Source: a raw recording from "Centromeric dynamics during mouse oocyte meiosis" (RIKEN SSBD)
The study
Confocal time-lapses of mouse oocytes in meiosis, on SUMO, PIAS ligases, Sgo2 and PP2A at centromeres, and on centromeric cohesion.

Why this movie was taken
It is one of several oocyte recordings, some with a fusion containing a Rec8 fragment that is cleavable by its name (Rec8f, used here), others with a non-cleavable one (Rec8f(nc)), presumably for comparison. The fusion, mNeonGreen-PIAS(dn)-Rec8f-CENP-C, tethers dominant-negative PIAS to kinetochores. Left panel: fluorescence, a maximum projection of 10 planes 2.6 µm apart; green is mNeonGreen on the fusion, magenta is H2B-mCherry (chromosomes). Right panel: transmitted light, middle plane only. 161 frames, about 5.86 min apart, 0 to 937.1 min; 0.119 µm per pixel, 30 µm field. The stage at the first frame and any treatment times are not recorded. Whole-field jumps are probably the microscope re-centring on the chromosomes. Depth is lost in the projection. Images are smoothed, gamma 0.8, with one fixed contrast per channel for this movie, so a weak channel can show mostly background; bleaching is uncorrected.

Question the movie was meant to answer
In an oocyte expressing this fusion, where and when is the green signal seen, does it change over time, and how do the chromosomes behave during the recording?

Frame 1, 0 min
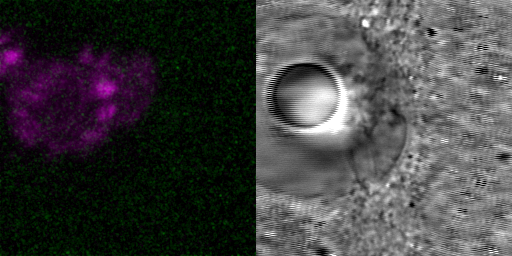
This mouse oocyte is in, or just leaving, prophase I arrest, when its homologous chromosomes are still paired as bivalents inside the large nucleus, the germinal vesicle. A round nucleolus about 8–9 µm wide stands in a smooth nucleoplasm against granular cytoplasm, and H2B-mCherry shows diffuse chromatin with a few brighter clumps, several beside the nucleolus, rather than compact bivalents. The nuclear border looks folded on one side, which could mean that breakdown of the envelope is near, but one transmitted plane cannot settle that.

On resuming meiosis, oocytes normally dissolve the nucleus, condense the bivalents, build a spindle and align them. Separase then cleaves Rec8 cohesin along the arms, so homologs separate and one set enters the polar body. Sgo2 with PP2A protects centromeric Rec8, holding sister chromatids together until meiosis II.

Here the CENP-C part should carry dominant-negative PIAS to kinetochores, probably to disturb local SUMO ligation. If separase can cut the Rec8 fragment, mNeonGreen may leave kinetochores when separase acts; where the tag goes would depend on the cut. For now the fusion makes no discrete kinetochore foci, only speckle at background level inside and outside the nucleus, so it is either not yet abundant or too weak to detect.

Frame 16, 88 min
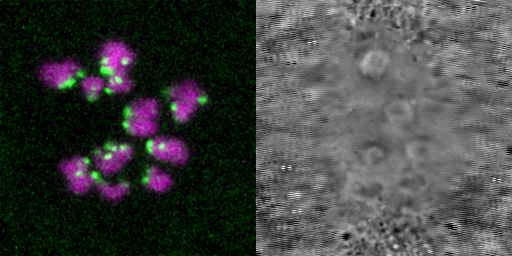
The oocyte has left prophase arrest and entered prometaphase I. At 23 min the nucleus was still smooth-edged with its large nucleolus; by 29 min the nucleolus had shrunk to a remnant about 3 µm wide and the border had blurred, so envelope breakdown fell between them. H2B-mCherry chromatin drew into a tangled mass, then resolved by 88 min into compact, separate bodies, probably bivalents, some overlapping in projection.

The fusion formed no foci at 29 min, faint ones at 35 min and bright ones by 47 min, at chromosome edges as expected for kinetochores; its total on the chromosomes peaked near 60 min. Loading within minutes of breakdown suggests that breakdown gave it access, or that CENP-C binding became permissive at M-phase entry; rising expression could contribute.

At 47 min many kinetochores cluster centrally with arms outward. In other mouse oocytes, a central microtubule mass produces this arrangement and then pushes chromosomes apart; the later spreading fits, though microtubules are unlabelled. Foci persist, with no sign of separase activity.

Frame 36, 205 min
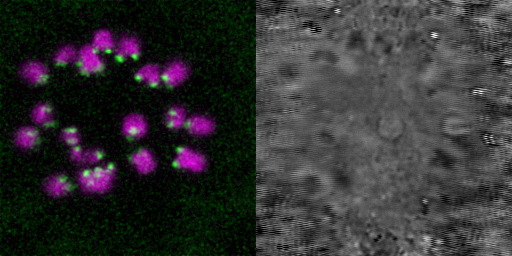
The oocyte remains in prometaphase I, at least 2.9 h after envelope breakdown, and its bivalents have spread around a chromosome-poor interior. The group first narrowed to a column about 15 µm wide at 129 min, then widened to about 23 µm by 187 min while its length stayed near 20 µm. The H2B-mCherry bodies are now compact and better separated. About 17–18 can be counted, compatible with the usual 20 bivalents given overlap.

Many kinetochores still face inward, often with paired foci on one side and arms outward. This fits the prometaphase belt known in mouse oocytes, where chromosomes lie around a growing microtubule mass. The granule-poor central cytoplasm agrees, but projection leaves the spindle axis uncertain.

No metaphase plate is visible, and few bivalents look stretched between opposed kinetochores, so most are probably not bioriented. Normal oocytes also take hours to do this, so no fusion-caused delay can be inferred. The fusion stays on kinetochores, but its total on the chromosomes has fallen by about 40% since 88 min while H2B-mCherry holds steady; bleaching, turnover or slower supply could each explain a gradual loss before any homologs separate.

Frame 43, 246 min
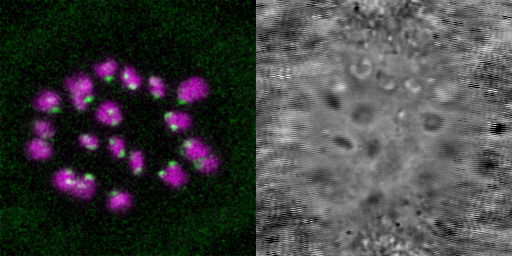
The oocyte is still in prometaphase I, rearranging its bivalents around the same central region rather than gathering them into a plate. The group stays about 23 µm wide and 18–20 µm long, but a crowded cluster at its edge breaks up by 234 min, leaving small bivalents spread across the interior. About 20 bodies can now be counted, the full mouse set, supporting the earlier reading that overlap hid a few.

Several small bivalents look elongated, some with fusion foci near opposite ends, so they may be coming under tension from both poles; rotation could give the same outline. Larger ones mostly keep kinetochores facing inward, so biorientation is probably partial at best. Some interior bivalents also show in the transmitted plane, so the core may not be chromosome-free, though that plane's focus depth is uncertain.

The fusion remains on kinetochores, perhaps slightly dimmer, without abrupt loss, and no homologs have separated. Nothing here suggests separase activation.

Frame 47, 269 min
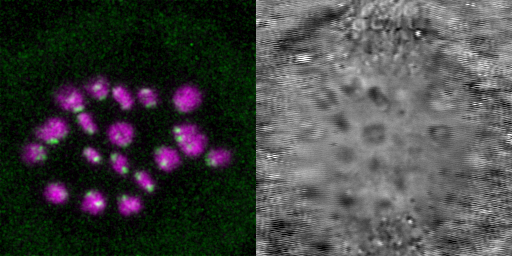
The oocyte is still in prometaphase I, but some small bivalents now look more convincingly under tension from two sides. Three interior ones are elongated, and their long axes, spread over about 50° at 258 min, have turned to within about 20° of one another by 269 min, with fusion foci near opposite ends in the clearer views. A fourth, which emerged from beside a larger bivalent by 252 min, lies the same way. Convergence on one direction makes chance rotation, which I raised earlier, less likely, and suggests opposed microtubule pulling along a common spindle axis.

These bivalents line up partly along that axis rather than side by side across it, so they are not forming a plate. Larger peripheral bivalents mostly remain rounded, many with kinetochores still facing inward. The group widens slightly to about 25 µm and shortens to about 16 µm, which could reflect spindle growth or tilting; projection cannot separate these.

Fusion foci vary in brightness but persist on most bivalents, and no homologs separate, so separase activity is still not evident.

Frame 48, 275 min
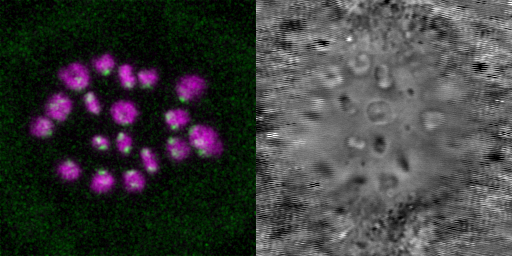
The oocyte is still in prometaphase I, and its small bivalents keep reorienting rather than settling on one fixed direction. Four elongated ones turn about 10–20° the same way within one interval, while a fifth, becoming rounder, turns about 15° the other way; for the outermost of the lower row, the turn undoes most of its opposite swing over the previous 11 min. The surrounding bivalents keep roughly the same arrangement, so rigid rotation of the whole group does not explain it. The microtubule array's axis may have shifted or tilted, or individual attachments may be changing; shared tension remains plausible but is not strengthened.

The three lower interior bivalents now lie more nearly side by side, a possible first step toward a plate. At one edge, a bivalent with two fusion foci has separated from an overlapping larger one by moving inward about 1 µm, and the group narrows to about 22–23 µm.

Most larger bivalents stay peripheral and rounded. The fusion persists on kinetochores and no homologs part, so separase activity is still not evident.

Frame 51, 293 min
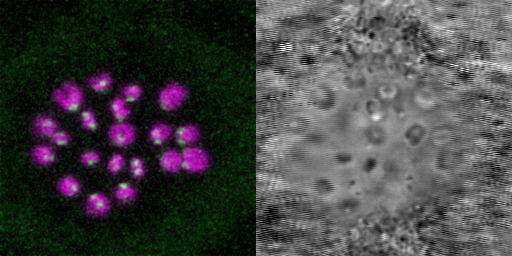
The oocyte remains in prometaphase I, its bivalents still shifting individually. A small bivalent with its own fusion foci gradually emerges inward from beside a larger one at one edge, while the opposite edge's large overlapping body resolves into two. Twenty bodies are now distinguishable, so these are probably overlapping bivalents coming apart, not homologs separating.

The tension evidence is mixed. One small interior bivalent keeps its orientation, with foci near opposite ends, as biorientation predicts. Others have shortened or turned differently, so the partly shared turning at 275 min did not last. These oscillations would fit attachments still being made and corrected, though tilting in the projection could also contribute.

The three lower interior bivalents now form a closer row, the outermost having shifted about 1.5 µm into line, mostly after 287 min. This is local alignment at best, as larger bivalents remain peripheral. Fusion foci persist without coordinated loss.

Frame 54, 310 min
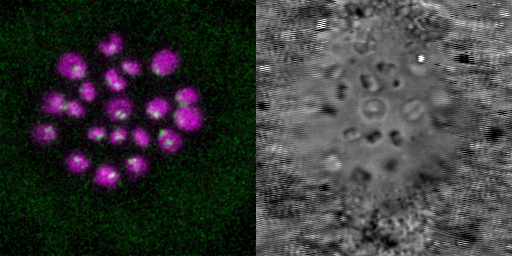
[310 min] The oocyte is still in prometaphase I, and its small bivalents keep moving toward local order. The three lower interior ones now form a nearly straight, evenly spaced row. At one edge, two touching large bodies part by 305 min, and one then abuts a smaller neighbour. Twenty bodies remain distinct, so separate bivalents are shifting, not homologs parting.

Tension signs are still unstable. A small bivalent with foci at opposite ends through 299 min has shortened by 305 min, while another tilts by 299 min and holds that orientation. Attachment correction and rotation could both explain this.

My earlier statements that no plate is forming were too firm. Smaller bivalents lie inside larger ones in a nearly round group about 20 by 18 µm, and many interior ones are sharp in one transmitted plane; a broad belt or plate seen nearly end-on could look like this. Peripheral kinetochores still often face inward, favouring a belt. The fusion persists on kinetochores.

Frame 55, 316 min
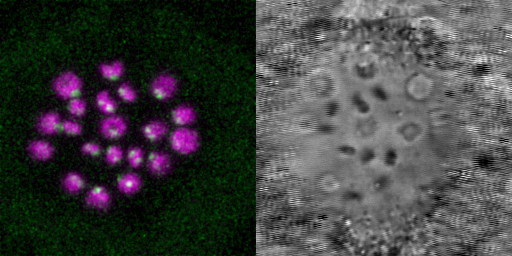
The oocyte remains in prometaphase I, still adjusting individual bivalents within an otherwise stable group. The whole array shifts about 2.5 µm, which may be re-centring, but its arrangement and 20 bodies persist. The interior row bends slightly as one end bivalent lags, while a larger neighbour at the other end closes in, making an oblique line of four. Elsewhere, a small bivalent moves about 0.7 µm relative to a large one and now touches it.

One row bivalent now shows fusion foci on opposite sides where none were clear at 310 min, which would fit tension from two poles or simply rotation into view. Several outer bivalents display kinetochores on their inner edges; one is notched, with its fusion focus inward and two arms outward. That again favours a belt around central microtubules over a completed plate, probably with many larger bivalents not yet bioriented.

The fusion shows no coordinated loss and no homologs part, so there is still no evidence of separase activity.

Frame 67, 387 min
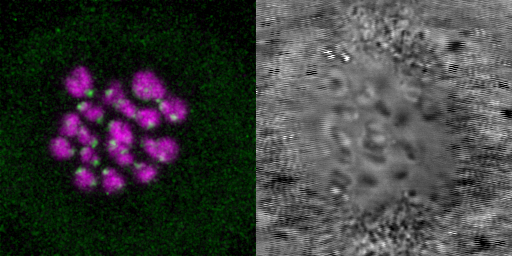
The oocyte is still in prometaphase I, but its bivalents are drawing together and more of them now look stretched between two poles. The group contracts gradually from about 20 by 18 µm to 16 by 15 µm, mostly after 363 min. Shrinkage in both directions argues against simple tilting, although changes in depth are hidden.

From about 363 min, several small bivalents lengthen along a similar oblique direction. By 387 min, some carry fusion foci at opposite ends, and a few foci project beyond the H2B-mCherry chromatin, as expected when microtubules pull kinetochores outward. This again points to a shared axis, and suggests growing biorientation and congression, though rotation could explain individual cases.

The lower interior row breaks up between 340 and 363 min, so it was a transient arrangement rather than the start of a plate. Overlap now prevents a reliable count, and no clear plate is visible. The fusion remains on kinetochores, although its total on the chromosomes is down to about a third of the 60 min peak after a gradual fall; no homologs segregate, so separase activity is still not evident.

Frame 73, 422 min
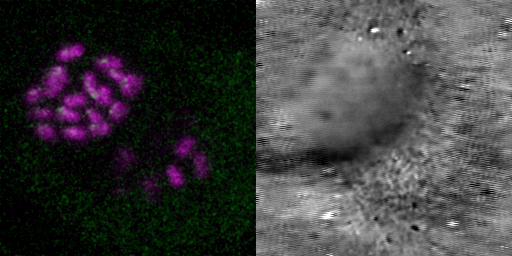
The oocyte has entered anaphase I: its bivalents split between 410 and 416 min, and homologs form two separate chromosome groups by 422 min. Until 410 min the bivalents stay intact and bear clear fusion foci. At 416 min smaller rods, more numerous, appear in overlapping sets, as expected when separase cuts arm cohesin. By 422 min one group holds at least 15 compact bodies, probably dyads; the other shows three clear ones and some faint ones, probably because most lie outside the imaged depth. A curved boundary now borders the larger group, perhaps a forming polar body or furrow.

The overlap at 416 min suggests the spindle axis was steeply tilted, so a plate seen nearly face-on is likelier than I allowed.

Fusion foci become dimmer but stay distinct: the brighter ones lose roughly a third of their intensity between 410 and 422 min, while the fusion on the better-seen set, relative to its H2B-mCherry, falls only from about 0.15 to 0.13. Much of the apparent drop is therefore half the chromosomes leaving the imaged volume. Partial separase release of mNeonGreen-PIAS(dn) from CENP-C would fit the rest, but so would a change in depth, and a wholesale loss did not happen.

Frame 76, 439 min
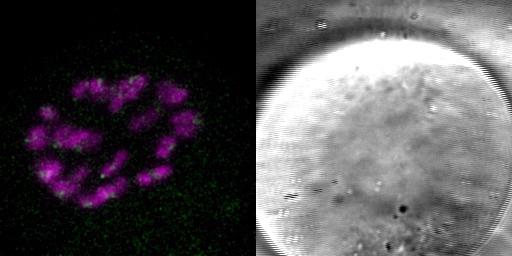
The oocyte has probably largely completed the first meiotic division, pinching one homolog set into a polar body, though abscission itself cannot be judged. Both sets are visible through 428 min, and their projected separation grows from about 14 to 16 µm. The transmitted plane then shows a rounded, smooth-edged body about 29 µm wide around the remaining visible set. That is far smaller than a typical oocyte, and cytoplasmic mNeonGreen is weaker there, so this is probably the polar body, unusually large, and the curved boundary at 422 min was probably its edge. The other set, presumably in the oocyte, leaves the imaged volume by 433 min as the microscope re-centres, so later frames may not report the oocyte's own chromosomes.

The followed set spreads from about 13 by 12 to 20 by 15 µm, mostly after 428 min. Its compact dyads loosen their grouping without decondensing, probably because the spindle no longer gathers them. About two dozen fusion foci remain on this set and keep nearly the brightness they had at 422 min, so the fusion is largely retained on these kinetochores. The other set shows no foci at 428 min, but it is too poorly placed in depth to compare.

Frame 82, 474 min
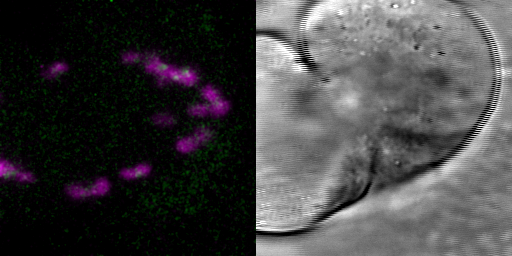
The body that probably represents the large first polar body is changing shape and begins to pinch into two lobes, carrying its dyads apart with it. It is rounded at 439 min, lengthens by 457 min, dents on one side at 463 min, and by 474 min has clefts on opposite sides. First polar bodies in mouse often divide or fragment, and cortical actomyosin contraction could drive this. Completion, or overlap of two cells, cannot be judged from one plane.

The H2B-mCherry set stretches in one direction, from about 20 to at least 28 µm by 451 min, while its width across stays near 15–16 µm. Dyads now ring an open centre, on both sides of the constriction, and part of the set has left the field. Cortical deformation or flow may carry them, rather than simple loss of spindle gathering as I suggested.

Several dyads remain two-lobed, some with a faint fusion focus between the lobes, which suggests that sister centromeres are still joined. No orderly sister separation is evident.

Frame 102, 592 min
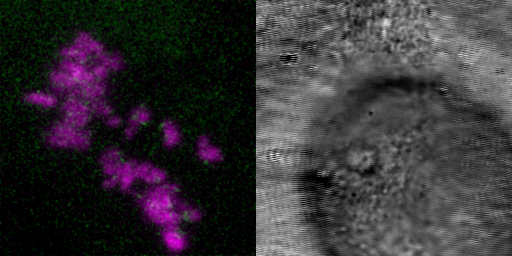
Deformation of the probable polar body continues, and the chromosomes in view may no longer be only its own. By 492 min one lobe is a nearly closed, rounded outline about 19 by 22 µm, abutting another surface, with dyads inside and outside it; this fits the pinching continuing, without proving division. Between 515 and 533 min its outline gives way to granular cytoplasm with stronger diffuse mNeonGreen, while the visible H2B-mCherry bodies increase from roughly ten to a crowded group. That jump is more likely re-centring or a shifted volume, bringing in oocyte cytoplasm and possibly the oocyte's own set, than sister separation.

The crowded chromosomes then draw together, mostly between 551 and 574 min, into two elongated clumps with a few bodies between them, an arrangement still present at 592 min. The clumps could be two sets overlapping in projection, one perhaps gathering on a meiosis II spindle, or chromatin aggregating in a polar body; an ordered plate or anaphase II is not shown.

Small fusion foci mark several chromosomes at 533 min and sink almost to speckle around 540 min, but they are distinct again from 562 min on one clump, and weaker ones lie over a diffuse signal on the other by 580 min. The dip followed the shift in imaged volume, so it is probably a depth effect rather than lasting loss.

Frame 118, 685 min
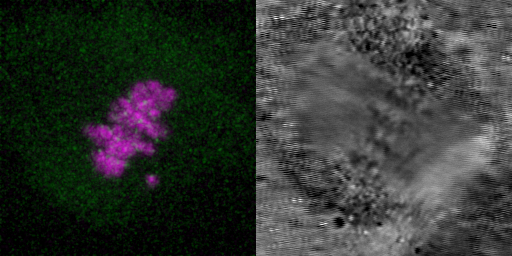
The oocyte's own dyads are probably gathering on a meiosis II spindle, which resolves the 592 min uncertainty in favour of two sets rather than aggregation in one polar body. The other set stays behind a curved cell boundary and drifts about 14 to 20 µm away by 621 min, then leaves view as the microscope re-centres. Diffuse mNeonGreen is stronger around the retained set, as expected for oocyte cytoplasm.

This set loosens and regroups: rods project from it at 656 min, it is gapped at 668 min, and by 685 min it forms an irregular band about 14 by 7 µm. A granule-poor zone appears in transmitted light and by 685 min flanks the band, as microtubules excluding organelles would produce. This suggests a broad, imperfect metaphase II plate.

Small bodies stay off it. One appears at 633 min and two lie 5–8 µm away toward the polar-body set at 638 min; one sits close to the opposite face at 656–662 min, and one about 3 µm off on the first side at 679–685 min. Each holds well under half an average dyad's share of H2B-mCherry, so they may be single chromatids or small unaligned dyads, if they belong to this set.

Fusion foci are faint but slightly clearer on chromosomes at 668–685 min; retained or newly made fusion could explain them. No orderly sister separation is evident.

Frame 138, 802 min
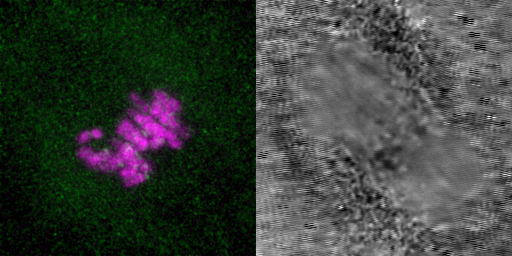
The oocyte holds a metaphase II plate without starting anaphase II, but a few chromosomes remain badly attached. The irregular band tightens by 744 min to about 15 by 5–6 µm, with parallel chromosome bars and granule-poor regions on both sides, strengthening the case for a bipolar spindle. It then loosens: rods project by 785 min, and at 802 min one end curls into a hook toward one pole.

Small bodies keep appearing on either pole side: one on the first side at 685 min, two on the other at 691 min and one there to 703 min, one on the first side at 709–720 min, two at 744–756 min and one to 767 min, then one on the second side at 779–797 min; none stands clear at 802. None is caught in transit, so these need not be the same bodies crossing. Two at a time would suit a pair of separated sister chromatids, whose lone kinetochores cannot balance both poles. A dyad or two may therefore have lost centromeric cohesion, though small unattached dyads or movement out of the imaged volume could look similar.

Fusion foci stay faint, with no coordinated loss. Most sisters evidently remain together, consistent with the metaphase II arrest known in unfertilised oocytes.

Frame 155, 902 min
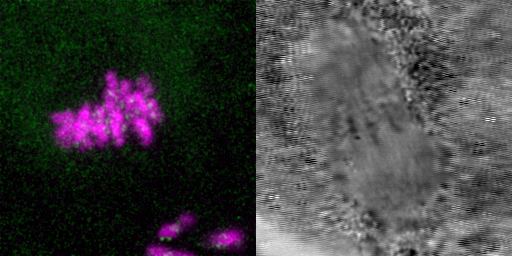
The oocyte still holds a metaphase II plate without anaphase II, while a few poorly attached chromosomes keep changing place. The hook at 802 min folds into a compact plate by 838 min. One stray lies toward one pole at 814–826 min and one toward the other at 843–849 min; at 855 min two bodies about 1.3 µm wide lie on opposite pole sides at once. At 867 min two lie close together on one side, one remains there at 879–884 min, and none stands clear at 902 min. At least two strays therefore exist. Separated chromatids remain possible, but small unaligned dyads are not excluded.

Granule-poor regions flank the plate, with faint striations running poleward, further supporting a bipolar spindle about 25 µm long. It turns slightly along with the plate.

Several fusion foci look clearer on the plate from 867 min. Others, some paired, mark chromosomes re-entering view about 16 µm away by 902 min, probably the polar-body set. Both sets therefore carry some fusion at kinetochores, retained or newly loaded.

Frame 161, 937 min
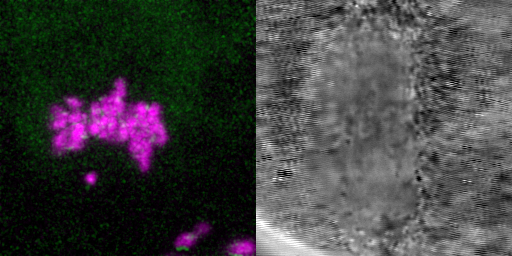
The oocyte ends the recording still in a metaphase II-like state, about 8.7 h after homologs separated, but its plate is loosening again. The ends splay from 914 min, both bend toward the same pole between 920 and 931 min, and by 937 min the plate is gapped, with rods projecting on both sides. The persistent granule-poor spindle region, now more upright, argues against spindle collapse; unstable attachments or weak centromeric cohesion could explain the disorder.

A stray lies about 2.5 µm off the plate at 908 min and 5 µm at 914 min, then vanishes; one reappears about 3.5 µm away at 937 min. At 914 and 937 min it carries slightly under half the H2B-mCherry of an isolated two-lobed body in the probable polar-body set, as a single chromatid would, although the smallest dyads could hold as little. At 914 min it has a single faint fusion focus at its plate-facing end, compatible with a chromatid whose kinetochore is pulled back toward the plate, but not proof of lost cohesion.

Weak foci remain on the plate and on probable polar-body dyads. The fusion was therefore strongest early in meiosis I, faded gradually through prometaphase, dimmed further as homologs separated, and never disappeared. No anaphase II occurred.

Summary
This mouse oocyte resumed meiosis and completed chromosome segregation for one division. Its nuclear envelope broke down between 23 and 29 min; bivalents then condensed, and the fusion marked kinetochores from 35 min. Through prometaphase I the bivalents spread around a central region, probably filled by microtubules. About 20 were countable from 246 min. Some small bivalents lay between opposed kinetochore foci by 269 min, and the group contracted by 387 min, suggesting growing biorientation, although no clear plate was resolved, perhaps because it was seen nearly face-on.

Homologs separated between 410 and 416 min, as expected when separase cuts arm cohesin. Fusion foci dimmed but remained. One set apparently entered an unusually large polar body, which deformed from 457 min. Re-centring then mixed the views: the two clumps at 592 min were probably two sets. From 685 min the followed set, probably the oocyte's, formed an irregular metaphase II plate. It tightened and loosened, with strays, until 937 min without anaphase II.

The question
The movie answers this partly. The fusion is undetected on chromosomes to 29 min, faint at kinetochores by 35 min and bright by 47 min. Its total on chromosomes peaks near 60 min, then falls gradually to about a quarter by 410 min while H2B-mCherry stays steady. Between 410 and 422 min the brighter foci lose roughly another third, but the fusion relative to H2B-mCherry on the set still in view hardly changes. Weak foci persist on the plate and probable polar-body dyads at 937 min. Bivalents congress slowly, homologs separate, and dyads form an unstable plate.

The anaphase dimming does not demonstrate separase cleavage of Rec8f: two companion recordings of the non-cleavable fusion show the same slow fall, and the one with homolog separation clearly in view dims about as much there. In both, foci brighten again on the set still in view during the next hour or two, more than in two other Rec8f oocytes; here the oocyte's set was out of view then, so that possible difference cannot be tested. Bleaching, turnover and depth remain as explanations, and retained and newly loaded fusion cannot be distinguished. Without an oocyte lacking PIAS(dn), neither prometaphase length nor plate disorder can be attributed to it.

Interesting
1. Small bodies repeatedly lie off the metaphase II chromosomes, sometimes two at once (633–937 min), and hold about a quarter to a half of an average dyad's H2B-mCherry. They could be single chromatids, perhaps one separated sister pair, implying lost centromeric cohesion, or small unaligned dyads. Off-plate bodies also occur with the non-cleavable fusion, so cleavage is not needed for them. Confidence is high for strays, low for cohesion loss. Counting kinetochores in spreads, staining Sgo2 and Rec8, and comparing oocytes without PIAS(dn) would test this.

2. The probable polar body is about 29 µm wide and begins to pinch by 474 min. Poor spindle migration to the cortex could explain its size, as in other mouse oocytes where failed migration accompanies large polar bodies (PMC4074394), and cortical contraction its shape. Confidence is moderate for size, low for cause. Whole-oocyte imaging of microtubules, actin and membrane would help.

3. Small bivalents occupy the interior and look stretched before larger peripheral ones (269–310 min). In other mouse oocytes, chromosomes that move to the inner region of the spindle equator also stretch earlier than outer ones (PMC12457643), so position, with size influencing it, may set the order of biorientation. Confidence is moderate for the pattern, low for mechanism, since end-on bivalents also look rounded. Three-dimensional tracking with chromosome-specific labels and cold-stable microtubule staining could test it.

